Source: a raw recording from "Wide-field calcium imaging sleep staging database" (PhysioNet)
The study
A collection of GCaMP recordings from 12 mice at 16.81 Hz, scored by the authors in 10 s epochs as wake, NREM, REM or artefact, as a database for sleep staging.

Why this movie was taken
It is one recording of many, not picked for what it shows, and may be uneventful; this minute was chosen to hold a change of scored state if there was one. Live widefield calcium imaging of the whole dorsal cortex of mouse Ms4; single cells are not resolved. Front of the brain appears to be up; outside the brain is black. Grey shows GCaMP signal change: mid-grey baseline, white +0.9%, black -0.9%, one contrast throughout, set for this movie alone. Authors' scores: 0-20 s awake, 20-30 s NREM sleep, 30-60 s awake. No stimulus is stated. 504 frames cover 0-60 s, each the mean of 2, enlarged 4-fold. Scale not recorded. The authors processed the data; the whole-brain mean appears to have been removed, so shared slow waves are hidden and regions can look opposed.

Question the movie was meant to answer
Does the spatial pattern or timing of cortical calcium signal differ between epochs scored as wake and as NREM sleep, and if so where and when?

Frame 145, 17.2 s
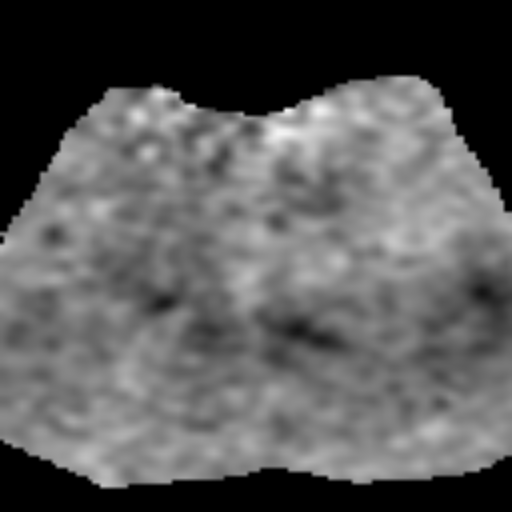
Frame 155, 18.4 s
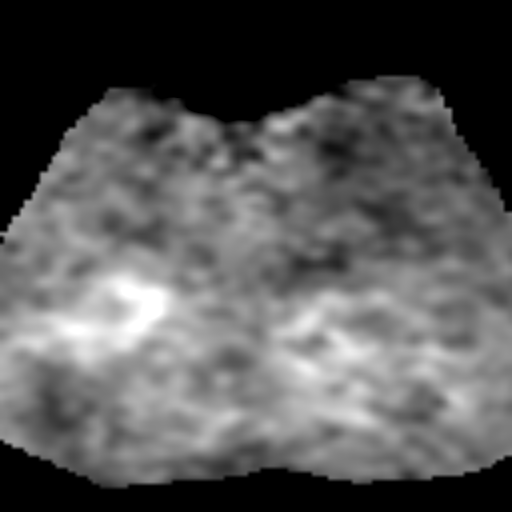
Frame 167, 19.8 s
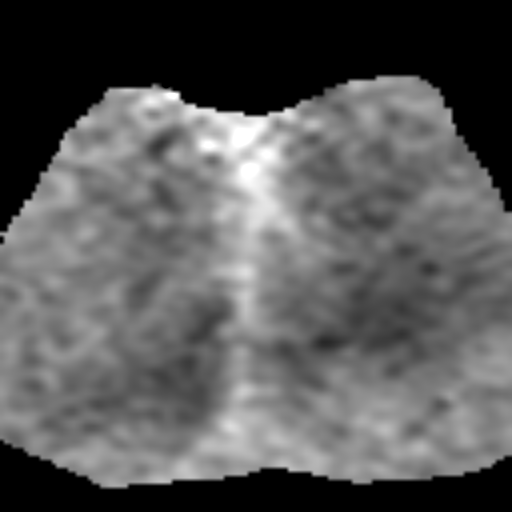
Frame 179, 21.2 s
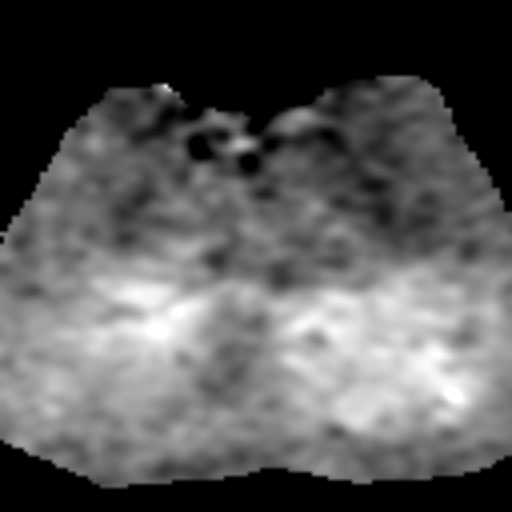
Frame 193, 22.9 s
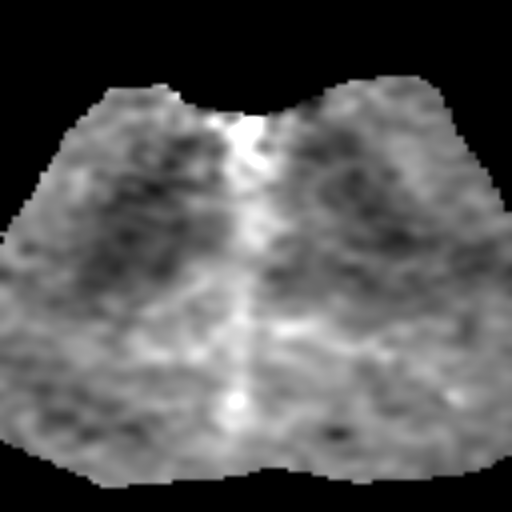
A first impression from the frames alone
Visual bursts are repeatedly followed by a parietal burst about 0.4-0.8 s later, in both scored states. Seen: a visual pulse precedes a parietal rise in five sequences (17.1 to 17.7 s, 20.8 to 21.2 s, 26.7 to 27.2 s, 29.0 to 29.8 s, 30.9 to 31.5 s). The order and approximate lag hold in wake before sleep, in scored NREM and in wake after it. At 20.8-21.2 s the activation moves forward, gradually in one hemisphere and in a step in the other. Inference: this may be a stereotyped posterior sequence too slow for direct axonal conduction, built by stepwise recurrent recruitment or by a subcortical organiser. Established: hippocampal sharp-wave ripples occur in both quiet wake and NREM and can accompany posterior cortical activation, so ripple-linked events are one candidate that would explain why the sequence ignores the score. Not every visual pulse leads to a parietal rise and the events were chosen by eye, so chance pairing is possible.

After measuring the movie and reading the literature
Visual bursts weakly precede parietal rises in one mouse
In one mouse, activity just in front of visual cortex tended to be higher shortly after a visual flash than shortly before it (56 of 89 flashes in three recordings), but this is a weak lean rather than a fixed sequence, is not significant in this minute alone, and was not seen overall in two other mice.

Tests that could not be run come first: the brain mean cannot be restored, there is no haemoglobin, movement or hippocampal record, and nothing was silenced. Cause is therefore untested. In this minute taken alone the main test also came out against the claim.

The five sequences are real. Visual pulses at 17.4, 20.7, 26.7, 28.9 and 30.8 s are followed by parietal rises, mostly peaking 0.5-0.7 s later. The rises begin abruptly and smoothly, as neural calcium should.

They are not a rule in this movie. After 28 detected visual events, parietal signal is no higher than after shifted times (p=0.28), and without the five picked sequences nothing is left (n=21, p=0.52). Distinct parietal peaks follow 21% of events and precede 14%.

Pooling the mouse's three movies reveals a small lean. Parietal signal is higher after than before 56 of 89 visual events (p=0.013), and 37 of 60 in the two held-out movies (p=0.035), though significance is lost at the strictest bilateral threshold. The left visual signal also leads left parietal in three of three movies, weakly (0.2-0.25) and at 0.24-1.07 s. The right peaks at zero lag but leans forward at event level. In two other mice the bilateral count is 36 of 78, and the left runs the other way, although their right side shows some raised signal afterwards.

Order does occur in both scores: the left lagged product is positive in 5 of 6 NREM and 11 of 12 wake epochs. It is not indifferent to the score, being larger in NREM on the left (p=0.013), with no difference on the right.

Processing could produce part of what is seen. Removing the brain mean pushes parietal cortex down during a visual pulse and fakes a rebound, and parietal signal might rise only relative to a fall elsewhere. A vessel-like texture follows visual activity by about 1 s, similar to the 0.65 s blood lag measured at Washington University. Against blood as the whole story, low-texture pixels share the lag and smooth parietal onset precedes the texture in four of five cases. Frame averaging is too short to matter, but choosing a 60 s excerpt around a state change may favour such events.

The nearest opened paper already describes visual-to-motor slow waves increasing toward awakening. Visual areas are late around sleep ripples, which fits the ripple idea poorly. What might be new is only a weak visual-then-parietal lean in one mouse. The dataset's own paper was not found.

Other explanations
1. Mean removal: it depresses P at the visual peak (left -0.040%) and independent V and P then give a false rise of 0.046 from t=0, but no raised absolute post level. So it exaggerates the visible jump; that simulation cannot rule out that P rises only relative to a later fall elsewhere. Likely contributor; sole cause about 0.15.
2. Residual blood signal: a branching vessel-like texture tracks PL (r 0.76-0.78), follows V by 0.95-1.31 s, and its removal lowers the left correlation 0.25 to 0.15 and 0.27 to 0.15, but not in fc5 (0.28 to 0.31); bright streaks at 22.2 and 32.4 s. Against: low-texture pixels share the lag, and in four of five sequences P rises before the texture. That the texture is vessels is inferred. Contributor to the tail about 0.5; sole cause about 0.1.
3. Chance plus picking by eye, no real order: about 0.2. For: main-movie nulls, other mice, many uncorrected tests. Against: a check.
4. Genuine posterior-to-anterior slow wave: about 0.2, overlaps the best explanation. Left NREM excess fits.
5. Ripple-linked event: about 0.03; no hippocampal recording.
6. Movement or arousal driving both: untestable here.
Duplicate frames and saturation excluded.

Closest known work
Nearest: PMC5401891 (passages opened): voltage imaging; a visual-to-motor posteroanterior slow-wave motif that grows toward awakening. Same: forward order from visual cortex near a state change. Differs: anaesthesia, waves over at least half the cortex. Left as new: only a weak visual-then-parietal lean in calcium across scored wake and NREM in one unanaesthetised-recording mouse, at a longer lag.
PMC5648115 (passages opened): Washington University GCaMP imaging with global signal regression; delays to the global signal within about 0.08 s; HbO2 lags GCaMP by about 0.65 s. No visual-event averages or sleep.
PMC7096182 (passages opened): sleep ripples activate retrosplenial/parietal and visual subnetworks most, medial to lateral, visual among the latest; does not fit visual first.
PMC9876570 (passages opened): awake ripples bring mainly voltage deactivation but increased glutamate signal, unlike sleep.
PMC9653484 (passages opened): sleep mesoscale calcium; somatosensory more active in NREM; no such lag in passages read.
PMC12119086 (passages opened): haemodynamic occlusion makes about 1% false fluorescence changes; supports rival 2.

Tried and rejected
My first draft called the effect one-sided; the pooled test shows event-level order bias on the right and lagged correlation on the left, so I withdrew that. Rise-from-event score rejected as biased. Texture regression ambiguous.
Results for the effect that single-movie nulls hid: right post-minus-pre p=0.007, 0.03, 0.013; Ms4_fc5 right 6 of 11 events followed by a P peak, p=0.000, Ms4_fc2 right asymmetry p=0.000, main right post level p=0.019 (other thresholds 0.085-0.30); left P peaks preceded by higher V in 12/14, 9/13, 9/11 (p=0.000, 0.12, 0.12).
Results against: Ms4_fc5 left 1 of 29 followed; right P peaks show no earlier V in the main movie, 11/20; Ms11_fc7 left reversed.
Cannot be run here: restoring the global mean, haemoglobin channels, hippocampal recording, silencing. Three of eight other movies not opened.

